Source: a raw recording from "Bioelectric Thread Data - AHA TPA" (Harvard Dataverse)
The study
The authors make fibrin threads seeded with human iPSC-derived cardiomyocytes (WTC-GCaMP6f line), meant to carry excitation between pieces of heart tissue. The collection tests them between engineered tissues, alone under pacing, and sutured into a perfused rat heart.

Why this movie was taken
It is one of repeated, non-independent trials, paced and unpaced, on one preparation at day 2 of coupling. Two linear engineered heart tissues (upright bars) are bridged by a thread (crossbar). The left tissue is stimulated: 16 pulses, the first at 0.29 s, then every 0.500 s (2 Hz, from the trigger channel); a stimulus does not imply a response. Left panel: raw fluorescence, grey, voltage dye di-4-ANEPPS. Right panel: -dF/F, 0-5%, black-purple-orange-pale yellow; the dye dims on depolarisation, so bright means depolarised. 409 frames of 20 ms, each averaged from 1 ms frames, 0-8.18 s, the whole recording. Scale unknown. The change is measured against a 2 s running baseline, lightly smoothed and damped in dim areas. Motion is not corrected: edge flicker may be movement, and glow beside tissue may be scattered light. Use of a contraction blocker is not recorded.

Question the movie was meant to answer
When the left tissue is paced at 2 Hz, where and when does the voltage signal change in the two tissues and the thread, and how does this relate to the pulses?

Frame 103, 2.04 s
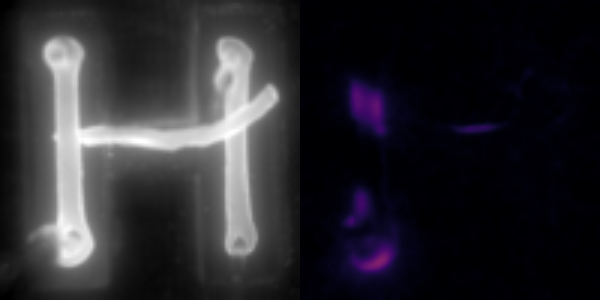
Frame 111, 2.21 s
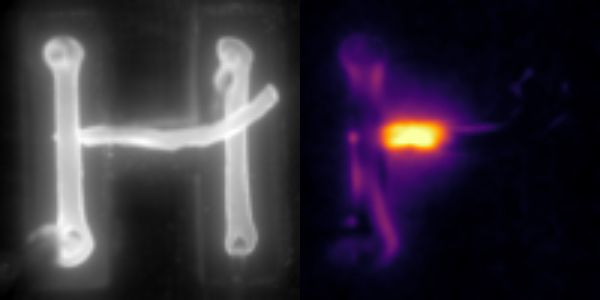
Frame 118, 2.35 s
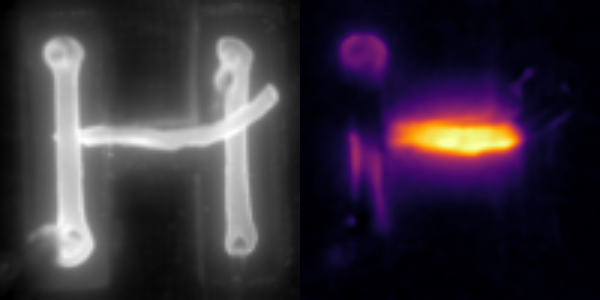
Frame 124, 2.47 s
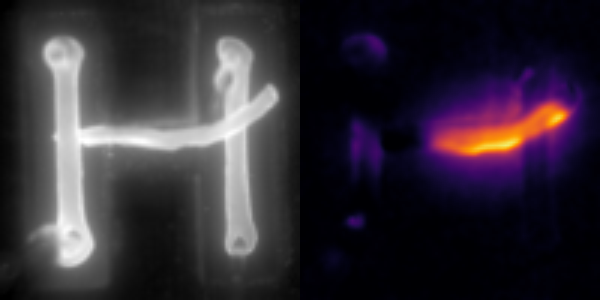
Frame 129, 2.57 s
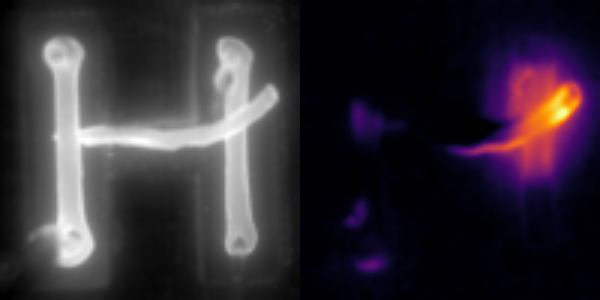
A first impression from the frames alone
The thread ignites about 0.3 s after a left-tissue wave arrives, when the adjacent muscle has nearly repolarised. Seen: in both beats (about 2.07 and 5.15 s) junction cells light up only as the tail of the left band leaves. The notes put arrival-to-ignition at about 0.3 s, against a local left-tissue depolarisation of about 0.24 s. Known: ordinary gap-junction drive works while the source is depolarised. Inference: direct drive at this spot is hard to reconcile with ignition after the source has largely gone. Possible explanations are a few slow, poorly excitable cells in the contact (decremental conduction), a longer hidden route through the overlap, entry from tissue further along the strip, or an automatic cell in the thread phase-shifted by the tissue. The summary reports entry within about 0.15 s in slow unpaced beats, so the delay seems to lengthen with rate.

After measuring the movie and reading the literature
At fast rates the thread fires late
When the left heart-muscle strip beats fast, the bridging thread fires about a quarter of a second after the wave reaches it, when muscle below the crossing has mostly recovered but muscle just above it is still active, so an ordinary weak, rate-sensitive contact can account for the delay.

The reader saw the bridging thread fire as a left-tissue wave was leaving, about 0.3 s after it arrived, and asked how recovered muscle could drive it. First, what is missing: the 1 ms data at the contact, calcium in the overlap, graded pacing and a freed thread could not be examined, so the cause is untested. All movies come from one preparation.

The late firing is real. The left strip beats every 0.62 s, unlocked to the pulses, and 2 of 12 evaluable waves enter the thread. Both ignite at one focus, the upper corner of thread and tissue edge, 0.43 s after the wave passes rows 52-56; 047 repeats this in 2 of 2 measurable ignitions at 0.38 s. Below the focus the reader's 0.29-0.32 s holds in 048. But in 4 of 4 ignitions muscle a few pixels above the focus is at plateau (86-109% of the usual peak), while row 48 below is at 10-20%, or roughly 28-36% in the raw panel. The source has gone on one side only.

The delay depends on rate. In slow spontaneous beats the same junction follows in 0.10-0.19 s (10 of 11), and 0.24 s after one short cycle; at fast rates 0.36-0.41 s. About half of the lengthening is slower conduction in the strip itself. At the opposite junction at 1.5 Hz, 10 of 11 waves cross: the lag grows from 0.411 to 0.457 s, one beat drops, the lag resets to 0.349 s and grows again; at 1 Hz 8 of 8 cross near 0.30 s. One such Wenckebach-like cycle was seen.

Several results limit this reading. Upper muscle is just as depolarised in all 15 failing waves, so it does not explain which wave succeeds. The fast movies show no growing lag before success. At 1 Hz and in unpaced beats the thread fires with upstream muscle still active, and in 057 the focus did not move when the active side changed. Entry from the downstream side is therefore possible, not shown; slow hidden cells fit nearly as well.

Could processing have made it? Raw traces agree on the late ignition. Smoothing, projection and the running baseline blur distances by 1-2 px and understate the residual below; 20 ms frames limit timing. They cannot show which cells touch.

The record gives no delays; no paper was found. The nearest opened work maps a rate-dependent step-delay with Wenckebach at the atrium-AV node border (PMC10154624). New here is the setting, and the length of the lag.

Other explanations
1. Slow or poorly excitable cells hidden in the overlap (stored, decremental delay). For: 0.12-0.25 s elapse at rows 40-44; fixed focus whichever side is active; edge signal plateaus first. Against: no propagating foot resolved (a 2-D, 20 ms view could miss it). About 25% as dominant cause; also a form of weak contact, so it overlaps the best explanation.
2. Automatic cell in the thread, phase-shifted by tissue. For: 3.1-3.5 s intervals lie near the unpaced 1.2-3.2 s range; one unpaced beat came from the right; thread fluorescence drifts in the depolarising direction between ignitions. Against: that drift is also in the background and runs through the record; intervals equal 5 waves (3.10 vs 3.10 s) and 6 waves (3.53 vs 3.53 s) with repeated lag, but this is one scorable interval per movie; thread follows at 1.23 s, and at 0.667 s from the other end. About 8%; a slow recovery or pacemaker slope helping the drive is not excluded.
3. Pulse capture. Onsets are about 0.25 and 0.35 s (048) and 0.09 and 0.12 s (047) after the preceding pulse: not locked. Under 3%.
4. Display, scatter or motion artefact. Under 3% for late ignition; the exact residual below the focus does depend on the baseline.

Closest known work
PMC10154624 (opened, passages), the nearest: di-4-ANEPPS mapping of rabbit AV node. Same: an electrotonic step-delay at a border between two excitable tissues grows with rate (26 to 89 ms over successive beats), then fails, Wenckebach. Differs: native atrium-AV node, shorter delays. Left as new: the same kind of behaviour at an engineered tissue-thread contact, with lags of 0.3-0.46 s, and firing after upstream muscle has largely recovered.
PMC12477673 (opened, passages): engineered tissues acutely implanted in rabbit heart; coupling delay 89 +/- 50 ms, ratios 2:1 to 4:1, one Wenckebach-like case. Differs: calcium signal, host-graft, field-effect model, no map of ignition.
PMC9081695 (opened, passages): simulated Purkinje-ventricle junction delay from source-sink imbalance. Differs: model, other cells.
PMC6004416 (not opened, search opening only): contracting fibrin microthreads seeded with stem-cell cardiomyocytes; coupling content unknown.
PMC5874259 (not opened, search opening only): source-sink mismatch and block in re-entrant tachycardia.

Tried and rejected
- Growing foot before success: just before onset the edge signal in 048 is 0.44-0.46% in igniting waves against 0.28-0.43% in 7 failing ones (slightly above all), but in 047 0.48-0.49% lies inside the failing range 0.44-0.59%. Not consistent.
- Stronger source before success: rows 38-41 0.96-0.98% against 0.81-0.99% (048) and 0.92-0.99% against 0.84-1.07% (047): no separation.
- Pacemaker slope in raw thread traces: drift confounded with bleaching/background; uninformative.
- First version took residual signal from failing-wave templates (2-12% at rows 46-48). Igniting waves and the raw panel show more; corrected.
- First version said 057 ignition always starts with downstream muscle active; not true of the post-pause beat, nor of 055; narrowed.
- Local rise at rows 43-47 as arrival in unpaced beats: contaminated by thread signal; rows 48-52 used. Row 38 may also be partly contaminated there.
- In 2 of the 7 beats of 032 rows 48-58 activate almost together (started near by), so their lag is less comparable.
- Last waves of 048, 047 and 057 not scored: the response would fall after, or too close to, the end of the record.

